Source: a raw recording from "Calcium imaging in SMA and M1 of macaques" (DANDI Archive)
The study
The authors express the calcium indicator GCaMP6f by AAV, mainly in projection neurons, in deep layers of the supplementary motor area (SMA) or primary motor cortex (M1) of four rhesus macaques. They image through an implanted gradient-index lens with a head-mounted one-photon miniscope while the awake animal rests or reaches to touchscreen targets for reward.

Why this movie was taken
The collection was made to compare neuronal activity between rest and reaching, and to test for synchrony and repeating sequences. This clip is M1 of male macaque U, 4 years old, in a reaching session; reach times are not in the file. Left: raw fluorescence, mostly out-of-focus glow. Right: same field, band-passed dF/F above each pixel's 25th percentile, asinh scale 0 (black) to +1.7% (white). Active neurons appear as bright spots; fine speckle is noise; tissue movement can also outline vessels or steady spots. 150 frames, 0 to 29.8 s, about 0.2 s apart (2 raw frames averaged, pixels binned 4x4). The excerpt was placed around one randomly chosen event from the authors' table. No motion or bleaching correction; orientation may be rotated or mirrored; scale not recorded.

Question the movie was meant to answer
Which M1 neurons, if any, change their calcium signal during this part of the session, when, and is their activity related in time?

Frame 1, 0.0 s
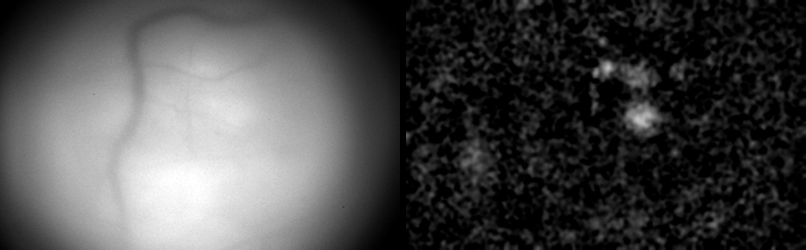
A small group of deep-layer M1 neurons already carries raised calcium as the clip opens, while most of the field is near its own baseline. These are probably mainly projection neurons, the class that sends motor cortex output to the spinal cord, brainstem and other brain areas. When such a cell fires, voltage-gated channels admit calcium, GCaMP6f binds it and brightens within tens to hundreds of milliseconds, then dims over some hundreds of milliseconds after a few spikes and more slowly after long firing. The signal therefore reports recent spiking, smoothed in time, and tests whether cells activate together or in sequence during reaching.

The largest signal is a broad, soft-edged spot in the vessel-poor tissue to one side of the fine vessels, its blur suggesting a soma somewhat out of focus. A smaller, sharper spot and a diffuse patch lie near the branching vessel, and a faint broad patch sits across the large vessel. Since no earlier frame exists, their onsets are unknown; they could be decaying from previous firing. The sharper spot lies beside the straight fine vessel rather than on its line, so it is probably a soma closer to focus; the thin streak below it does follow the vessel and needs a separate explanation. The raw glow is mostly out-of-focus neuropil and resting indicator, so its brightest region need not be the most active.

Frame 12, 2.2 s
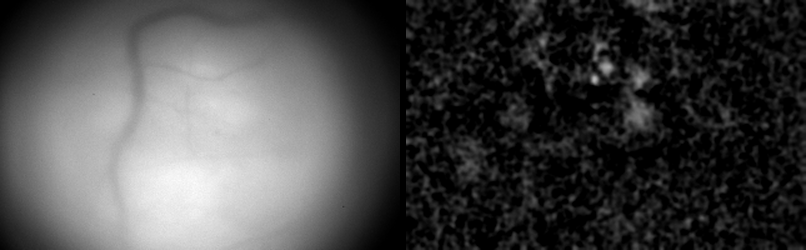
The neuron behind the broad spot probably kept firing for about the first 1.4 s, then slowed. Its GCaMP6f signal stays high, with small fluctuations, until then and has lost about a third by 2.2 s. A single brief burst would have faded sooner, so repeated spiking, with calcium entry balancing clearance, fits this plateau better. The diffuse neighbour near the branching vessel holds its level throughout, so the two share elevated activity but show no clear common onset or sequence.

The small sharp spot also keeps its place and its strong signal for the whole interval, as expected of a second, better-focused soma that fires continually. The faint broad patch across the large vessel is equally steady and well above noise when frames are averaged, so a fourth, blurred source is probably active too.

Beside the sharp spot, bright segments change position along the thin straight vessel, whose dark line is also uneven in raw fluorescence. They travel toward the large vessel's arch. Passing blood cells, which absorb light, and plasma gaps probably cause this. My earlier caution about the streak is therefore best answered by blood flow, separate from the neuron next to it.

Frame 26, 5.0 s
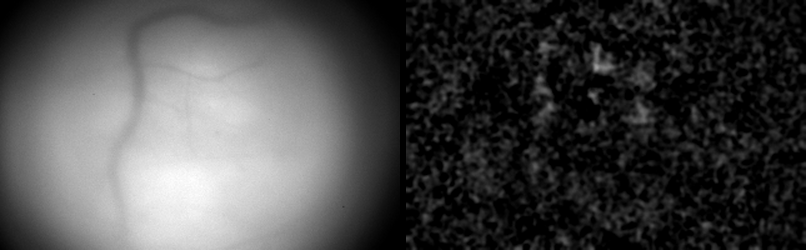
The initially active neurons keep firing, but at a declining rate. The broad-spot neuron's GCaMP6f signal fades slowly, to roughly half its starting level by 4-5 s. That is far slower than indicator clearance after a brief burst, so spiking probably continues while it thins out. A small bump near 2.8-3.2 s, shared by the diffuse neighbour, is hardly above noise. The neighbour stays near its full level until about 3.2 s and then declines, so the two may share input, although optical spread between them could also contribute.

The small sharp spot reaches its strongest signal at about 2.4-2.8 s and then weakens with fluctuations, without leaving its place. Segments moving along the fine vessel next to it alter its outline from frame to frame, but they travel while the spot does not, so a soma firing in an irregular pattern fits better than blood flow.

A patch beside the lower large vessel brightens at 3.2 s and flickers weakly from 3.6 s onward, suggesting low activity in another neuron. The patch across that vessel holds its initial level until nearly 4 s before starting to fade, so it is a real if blurred source. Faint elongated brightening along the large vessel probably reflects slight movement or calibre change.

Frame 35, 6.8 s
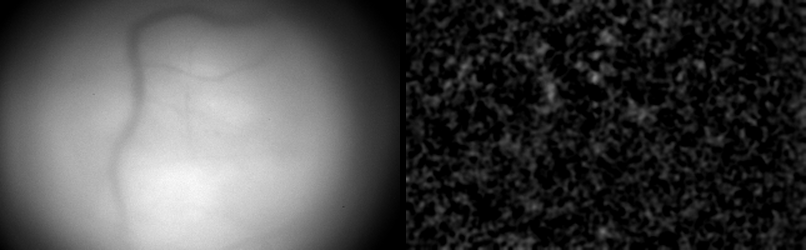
The active group of deep-layer M1 neurons quiets gradually rather than stopping together. The broad-spot neuron still carries about a third of its initial GCaMP6f signal between 5 and 6.8 s, and the patch across the large vessel falls to about half. The diffuse neighbour drops faster, to about a third after 6 s. This long overlapping fade suggests that drive to several cells is subsiding, though each follows its own course.

The sharp-spot neuron beside the fine vessel breaks the trend. Its signal climbs again at 5.6-5.8 s, stays up through about 6.4 s and is weak by 6.6-6.8 s. The spot keeps its place while the thin segment beside it moves along the vessel, so a renewed burst followed by calcium clearance is the likeliest explanation. The broad spot and the neighbour show no matching rise, so this burst belongs to one cell; one event cannot establish a sequence.

Brief streaks on the large vessel probably reflect flow, calibre change or slight movement.

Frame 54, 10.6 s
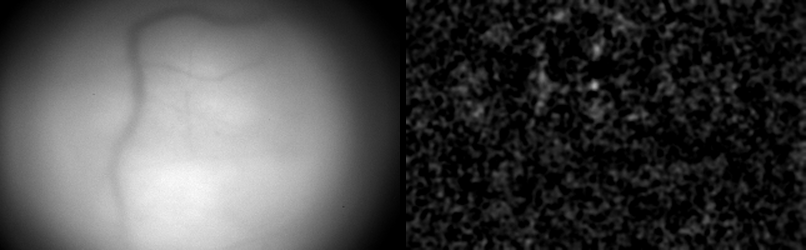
The last of the initially active neurons falls silent here. The sharp-spot neuron beside the fine vessel gives one more rise, peaking at 8.0-8.2 s in its usual place, then drops within about half a second and is at baseline by 9 s. The broad-spot neuron keeps only a small remnant, and the diffuse neighbour is at baseline from about 7 s. Their quiet need not be complete: in mouse cortex imaged over a wide field, even two-spike GCaMP6f events were detected less than half the time (PMC8060029).

From then on most of the changing signal comes from blood vessels. Along the straight fine vessel, bright segments strengthen from 8.8 s, each advancing toward the large vessel's arch from frame to frame with dark gaps between. Passing red cells that absorb light, separated by plasma gaps, fit this pattern. The segments run alongside the sharp-spot neuron rather than through it, which keeps the two signals apart.

The large vessel lights up in sections at 7.4-8.0 s, then along its upper arch at 8.8 s, is faint by 9.4 s and partly returns by 10.6 s, probably through small calibre changes or tissue movement. A faint patch across it at 10.0-10.6 s may be weak out-of-focus activity.

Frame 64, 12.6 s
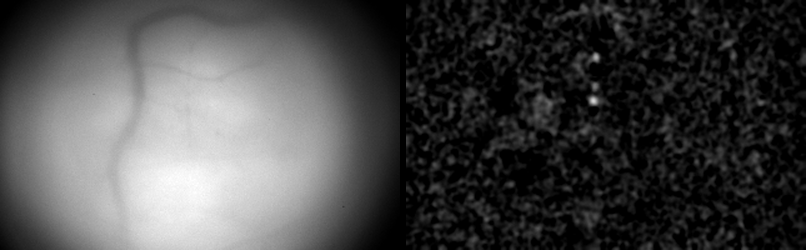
One deep-layer M1 neuron probably fires a brief burst here. A compact, soft patch beside the lowest part of the large vessel, absent at 10.6 s, jumps to its peak by 11.0 s and falls to about half within 0.4 s. It then lingers weakly to about 12.2 s. That fast rise and prompt partial fade fit GCaMP6f reporting calcium entry and then clearance, with a few further spikes possible; vessel movement could contribute to the weak tail. The patch lies several vessel widths further along the vessel than the one that brightened at 3.2 s, so these are two different sources. The broad-spot neuron and the sharp-spot neuron stay quiet, so there is no joint activation.

Along the straight fine vessel, a bright segment advances steadily toward the large vessel's upper arch from 10.6 to 11.6 s, and later segments follow. Slow flow of plasma gaps between red-cell groups fits.

Elongated brightening on the large vessel peaks at 11.6 s, probably from calibre change or movement; the rounder faint patch there at 12.6 s is ambiguous.

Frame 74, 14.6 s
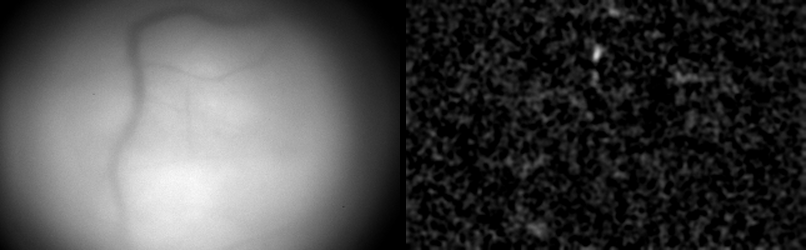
Blood moving through the straight fine vessel provides the clearest signal, and it speeds up at a fixed place. One bright segment can be followed in every frame from 12.6 to 14.6 s as it travels toward the large vessel's upper arch, slowly at first, then about three times faster once it has passed the junction with a faint side branch. Earlier segments accelerated over the same stretch, so the change belongs to the vessel rather than to this moment. Blood joining from the side branch, perhaps with a narrower lumen beyond, would explain it. In the raw fluorescence the dark line lengthens behind the segment, as expected if a packed red-cell column absorbs light behind a plasma gap.

The sharp-spot neuron may briefly fire again. A small brightening returns to its fixed site at 13.0 s and is gone by about 13.4 s, at roughly half the signal of the opening seconds. Such a short transient suits a few spikes reported by GCaMP6f at this sampling, though noise and the adjoining vessel leave it tentative. A diffuse patch toward the arch is weakly raised at about the same time.

The broad-spot neuron stays quiet. The soft patch at the lowest part of the large vessel, where a burst appeared at 11.0 s, is raised again by 14.2-14.6 s.

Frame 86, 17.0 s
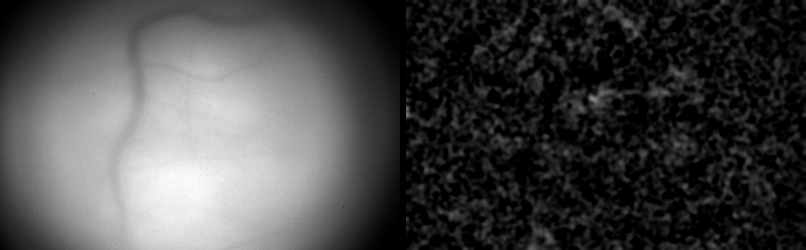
The neuron beside the lowest part of the large vessel may be weakly active through much of this interval. Its soft patch, at the site of the 11.0 s burst, stays raised until about 16.2 s and then weakens. That persistence fits low-rate spiking with repeated small calcium entry, although calibre change of the adjoining vessel remains possible.

The moving segment in the straight fine vessel reaches the large vessel's upper arch around 15.0-15.4 s and disappears, supporting passage of a plasma gap into that larger channel. The fine vessel's dark line then extends further toward the arch, as absorbing red cells probably refill it. From about 16 s the faint side branch itself brightens as a thin line from its far end to its junction with the fine vessel. The diffuse patch strengthening at 16.2-16.6 s sits at that far end, and the elongated spot at 16.6 s sits at the junction. Red-cell-poor blood filling this branch explains all three better than separate neurons firing, and it supports the side branch as a tributary.

The sharp-spot neuron shows no transient, and no shared neuronal timing is evident.

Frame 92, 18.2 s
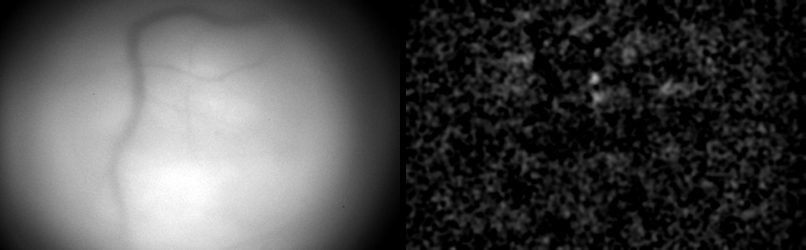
Several deep-layer M1 sources probably become active close together at the end of this interval. The sharp-spot neuron beside the fine vessel brightens in a single step at 17.8 s, from near baseline to a level close to that of the opening seconds, and has lost more than half of it by 18.2 s, as expected when a short burst is followed by calcium clearance. A diffuse patch between the arch and the branching vessel is raised over the same frames, and from 18.0 s a weak broad patch brightens across the large vessel. The overlap hints at shared input, but one episode of weak signals cannot establish synchrony.

The bright area where the fine vessel meets its faint side branch is better explained by blood. It is the latest stage of a segment that has been creeping along the fine vessel for about two seconds, and at 17.0-17.6 s it meets brightening that runs in along the side branch, which accounts for its extent beyond the vessel's narrow line. From 17.6 s it divides, its leading part moving on toward the arch while the trailing part lags at the junction, probably as plasma gaps separated by absorbing red cells.

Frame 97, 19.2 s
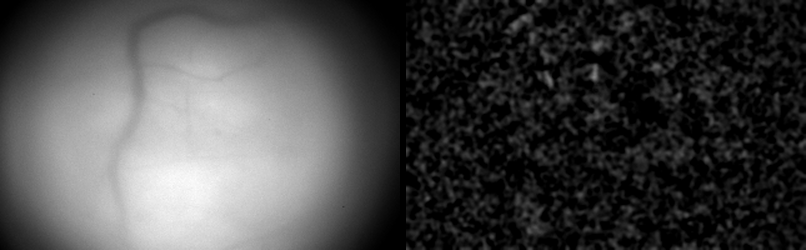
The brief multi-source activity in deep-layer M1 dies away. The sharp-spot neuron's GCaMP6f signal returns to baseline by about 18.8 s. The weak broad patch across the large vessel stays raised to 18.8 s and is nearly gone by 19.2 s, and the diffuse patch toward the arch fades over the same period. Their endings overlap loosely, as separate cells or neuropil with a common drive might, but the signals are too weak to order. The broad-spot neuron stays quiet.

Blood flow in the straight fine vessel remains the strongest signal. Both parts of the divided bright area now travel toward the large vessel's arch. The leading part runs faster because it is already in the stretch beyond the side-branch junction, where segments habitually speed up, so the space between them widens until about 19.0 s. By 19.2 s the leading part is faint and diffuse, while the trailing part is drawn out along the vessel. Two plasma gaps separated by light-absorbing red cells fit this well.

Short streaks along the large vessel at 19.2 s probably reflect slight movement or calibre change.

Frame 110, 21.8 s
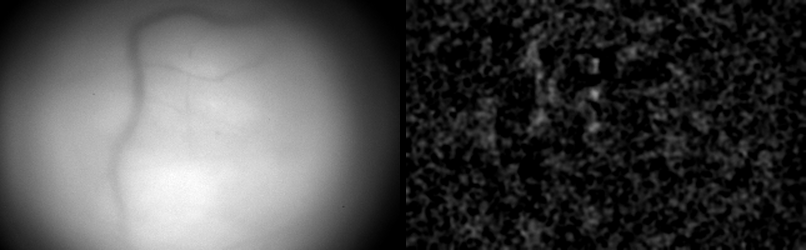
The vessels dominate again, and no deep-layer M1 neuron shows a convincing transient; the broad-spot and sharp-spot neurons are both at baseline. In the straight fine vessel the earlier pair of segments is nearly gone by 19.6 s. A compact new one at 20.0 s then travels toward the large vessel's arch at a fairly steady pace through 20.4 and 21.0 s. Others follow, and by 21.8 s three spots are strung along the vessel, as expected if plasma gaps alternate with light-absorbing red cells. No spot stays in place to brighten and decay as an active soma would.

A patch beside the lowest large vessel strengthens from 20.0 to 20.4 s and fades by 21.0 s, a plausible calcium time course. However, it is drawn out along the vessel, and by 21.4-21.8 s the upper and middle vessel brightens similarly, in parts as parallel strands. Calibre change or slight tissue movement therefore seems likelier here. This makes the weak, lingering signals at that site doubtful as firing, though it does not explain the abrupt, rounded onset at 11.0 s.

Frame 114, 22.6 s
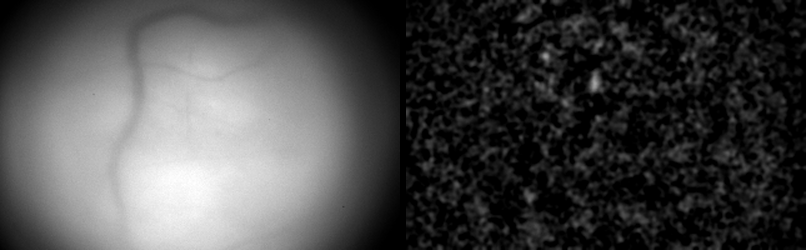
Slow blood flow through the straight fine vessel still gives the only signal that can be tracked, and no deep-layer M1 neuron shows a convincing transient. The middle of the three spots barely moves between 21.8 and 22.0 s, then creeps toward the large vessel's arch through 22.6 s, becoming longer and brighter. The leading spot moves further ahead at first, widening the dark interval between them until about 22.2 s. They then advance roughly together, and the leader is almost lost by 22.6 s. The third spot becomes too faint and broken to follow. This fits a plasma gap lengthening between columns of light-absorbing red cells, and the steady drift argues against a fixed soma as the source.

A diffuse patch between the arch and the branching vessel is weakly raised again, where one brightened near 18 s, but it has no sharp onset. Patches along the large vessel change from frame to frame, including a streak beside its lower part at 22.2 s that weakens by 22.4 s. Because it follows the vessel's edge, slight movement or calibre change is likelier than firing. The broad-spot neuron remains quiet, and no shared neuronal timing emerges yet.

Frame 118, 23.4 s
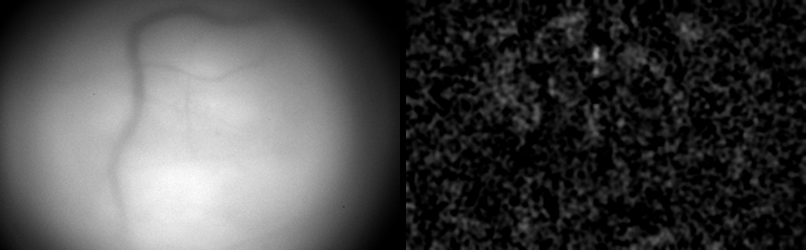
The sharp-spot neuron beside the fine vessel probably fires briefly again. At 22.8 s a soft patch appears at its fixed site, touching the moving segment but not travelling with it, and weakens over the next 0.2-0.4 s. A diffuse source between the arch and the branching vessel is strongest at 23.0-23.2 s and still faintly present at 23.4 s, and a weak broad patch begins to brighten across the large vessel. The same three sites brightened close together near 18 s. This second pairing makes chance less likely and shared input more plausible, but all are weak, and the passing segment could add light beside the neuron.

Blood moving through the straight fine vessel remains the strongest signal. The elongated segment advances toward the large vessel's arch in every frame, with a larger step by 23.2 s. Both ends advance. From 23.2 s it divides into a brighter leading part and a weaker trailing one, probably because light-absorbing red cells come between two plasma gaps. In raw fluorescence the vessel's line looks darker behind the segment at 23.4 s, as expected if packed red cells follow.

The patch beside the lower large vessel strengthens at 22.8 s and is gone by 23.0 s. Lying along the vessel, it probably reflects movement or calibre change.

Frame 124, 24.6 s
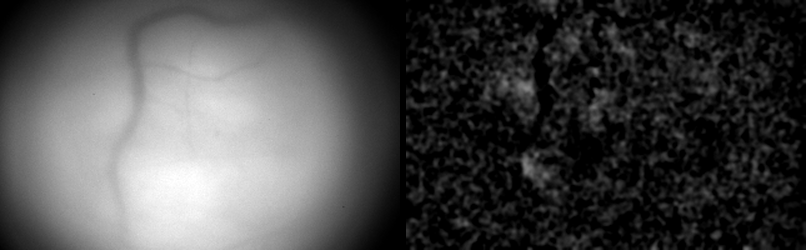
Activity is returning to deep-layer M1, with sources on both sides of the large vessel brightening in turn. The broad patch across the large vessel, already rising at 23.0 s, builds through 24.6 s; it is not the faint source that was active across the vessel at the start, which lay further along and stays quiet. A second source, beside the lower large vessel, appears at 24.2-24.4 s and brightens quickly by 24.6 s, at the site that flickered weakly around 3.2 s. Their persistence suits out-of-focus somata or neuropil reporting calcium through GCaMP6f. The first leads the second by about a second here, which does not by itself make a sequence. The sharp-spot neuron's site is also weakly raised.

By 24.4-24.6 s part of the large vessel becomes a dark strip. It dims slightly without measurably widening, so greater blood absorption or a slight focus change is likelier than dilation; band-pass filtering could then exaggerate brightness along its edges.

The broad patch beside the lower half of the straight fine vessel is probably red-cell-poor blood rather than a neuron, because it drifts slowly toward the arch. The earlier plasma-gap signal fades near the arch by 24.2 s as red cells refill the vessel.

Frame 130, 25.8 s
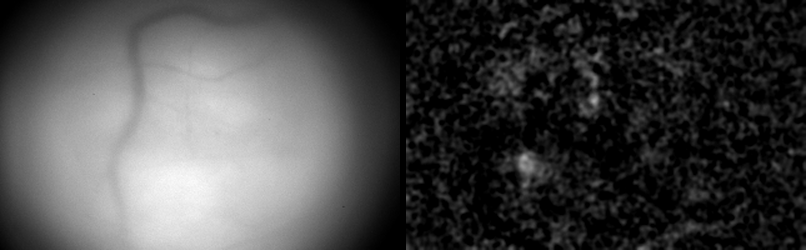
At least two deep-layer M1 sources are active together, probably through repeated spiking. The dark strip along the large vessel shrinks and is essentially gone by 25.2 s, yet the patches beside its lower part and across it persist, so vessel darkening or filter edges no longer explain them well. The GCaMP6f signal across the vessel is strongest around 25.0-25.4 s and starts to decline by 25.6-25.8 s. The lower source becomes rounder by 25.2 s and holds a plateau near its maximum, slightly higher again at 25.8 s, as expected if calcium entry keeps pace with clearance. The source across the vessel rose first and is first to fall, while the lower one is still at its height. Overlapping but offset activity could reflect partly shared input without establishing synchrony or sequence.

A patch near the field edge, across the large vessel, flickers at 25.0 s and is gone in the next frame, too little to interpret.

Beside the fine vessel, a diffuse glow creeps toward the side-branch junction, while from 25.4 s narrow segments form along the vessel itself. Red-cell-poor blood probably explains most of it. The broad-spot neuron stays quiet.

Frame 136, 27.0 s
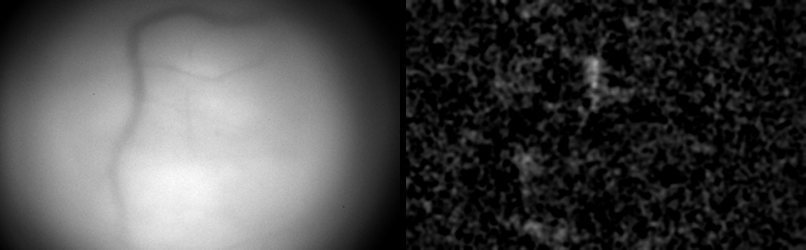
The neuron beside the lower large vessel is slowing its firing. Its GCaMP6f signal peaks at 25.8-26.0 s, then declines in place to about two thirds of that level by 27.0 s. So gradual a fade from a fixed, rounded source suggests that spiking thins out rather than stops, and strengthens the case for a real cell. The source across the large vessel declines over the same second and is weak by 26.6-27.0 s, so the two overlap without ending together.

A further source near the field edge, across the large vessel, is weakly raised from 26.2 to 27.0 s, at the site that flickered at 25.0 s. Several times its local noise, it suggests low-rate firing beginning in another cell.

At the fine vessel's side-branch junction, a bright patch with a soft sideways extension lingers until 26.8 s. It is part of a broad, slow band that has been creeping up the vessel, so red-cell-poor blood held at the confluence is likelier than weak firing. By 27.0 s it has dimmed and an elongated segment lies nearer the arch.

Brief strands on the large vessel at 26.2-26.4 s suggest movement or calibre change. A patch at its lowest part brightens by 27.0 s, at the site of the 11.0 s burst, and remains unresolved.

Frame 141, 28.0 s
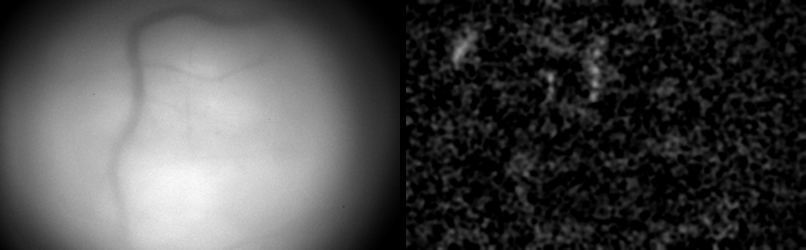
The deep-layer M1 source near the field edge, across the large vessel, becomes strongly active. Its GCaMP6f signal had been only weakly raised since about 26.2 s. It more than doubles between 27.6 and 27.8 s and is higher still at 28.0 s. The abrupt step suits calcium entry during a burst on top of low-rate firing, though its elongated shape leaves slight movement or neuropil possible.

The neuron beside the lower large vessel keeps most of its signal to about 27.4 s and then falls to less than half its peak by 28.0 s. Its small ups and downs are within noise, so a steady loss of firing describes it better than separate bursts. It is declining as the edge source climbs, but one such pairing does not establish a sequence. The patch at the lowest part of the large vessel stays raised until 27.4 s and then fades, a time course that would suit a brief transient at the site of the 11.0 s burst.

A small streak along the large vessel's inner edge strengthens from 27.4 to 27.8 s while drifting toward the arch, so flow or wall movement is likelier than a fixed soma. The fine vessel's bright segment peaks at 27.6 s, then breaks into beads along the vessel by 28.0 s, probably a plasma gap split by red cells.

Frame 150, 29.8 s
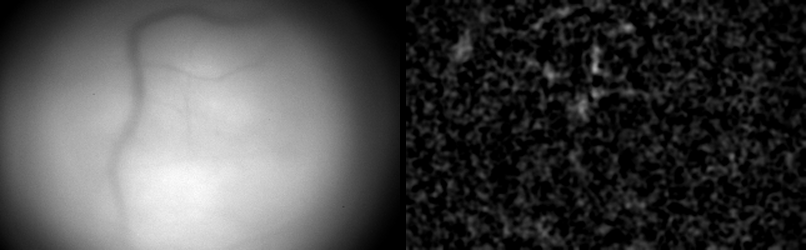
The neuron near the field edge gives the clip's clearest calcium onset. Its GCaMP6f signal builds to a peak at about 28.6-28.8 s, then declines in place but still holds roughly 60% of that peak when the clip ends. A rise lasting about a second and so slow a fall suggest a train of spikes that continues while it weakens. Strands outline the large vessel at 28.4 s, probably through slight movement, but vanish by 28.6 s while this source is still strong. My caution about movement at 28.0 s was therefore probably excessive; the elongated shape may come from lens aberration near the edge.

The lower large-vessel source sinks to baseline by about 29 s, while the edge neuron is still near its height.

On the straight fine vessel, the beads merge, shorten and become a compact spot at 29.2 s, then form a thin line by 29.8 s, as plasma gaps would. The sideways extension at 29.2 s falls on the sharp-spot neuron's fixed site and is weak by 29.4 s, so that cell may have fired briefly once more. A soft patch near the faint side branch strengthens only at the end, so its decay cannot be tested.

The clip thus shows separate, sometimes overlapping activity, not established synchrony or sequence; any relation to reaching remains unknown.

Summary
When a deep-layer M1 projection neuron spikes, calcium enters and GCaMP6f brightens, then dims as the cell clears it. Four sources were already active at 0 s: a broad spot, a diffuse neighbour, a small sharp spot beside the straight fine vessel and a faint patch across the large vessel. They faded gradually, over several seconds, so firing probably thinned out rather than stopped. The broad spot fell to half by 4-5 s and to baseline by about 11 s. The sharp-spot neuron rose again at 5.6 and 8.0-8.2 s, was at baseline by 9 s, and gave brief, weaker transients at 17.8 s and probably 13.0, 22.8 and 29.2 s. A source at the lowest part of the large vessel burst at 11.0 s. A second source across the large vessel built from 23.0 s, strongest at 25.0-25.4 s. Another beside its lower part rose at 24.2-24.4 s, peaked near 26 s and ended by about 29 s. An edge source, weak from 26.2 s, stepped up at 27.8 s, peaked at 28.6-28.8 s and was still at about 60% at the end. Blood moving through the straight fine vessel was visible throughout, probably as plasma gaps between light-absorbing red cells.

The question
The movie answers this partly. The broad spot, its neighbour, the sharp spot (0-9 s) and the edge source show the most convincing calcium changes. The two large-vessel sources of 23-29 s are probable, since they outlast the dark vessel strip of 24.4-24.8 s. The sharp spot's later transients and the 11.0 s burst are less certain. Activity overlaps in two ways. The opening sources fade over the same seconds, though the broad spot falls first. Near 18 and 23 s the sharp spot, a diffuse patch toward the arch and the second patch across the large vessel brighten within about half a second of each other. These are few, weak events, so neither synchrony nor a repeating sequence is established. Without reach times, any link to movement is untestable.

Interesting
1. Segments in the fine vessel always move toward the large vessel's arch and speed up about 3.5-fold at one fixed stretch, beginning where a faint side branch joins and itself brightens at 16-18 s. Tributary inflow, as in a venule, would explain it, perhaps with a narrower lumen. I am confident of the flow and its direction, less of vessel type. Faster imaging with labelled plasma would test it.

2. The out-of-focus glow swells and sinks by about 6% roughly every 4-6 s, and after 9 s the sharp spot and the arch-side patch tend to brighten with it. This could mean shared population input, perhaps paced by trials, but confidence is low: blood volume and oxygenation also change tissue fluorescence (PMC12119086). Aligning glow and cells to reach times, with a calcium-independent channel, would test it.

3. The large vessel darkens at 24.4-24.8 s while nearby sources brighten, but it does not measurably widen. That argues against dilation coupled to activity and leaves absorption or focus; confidence is low because the change is small. Motion-corrected diameter measurements averaged over many events would test it.

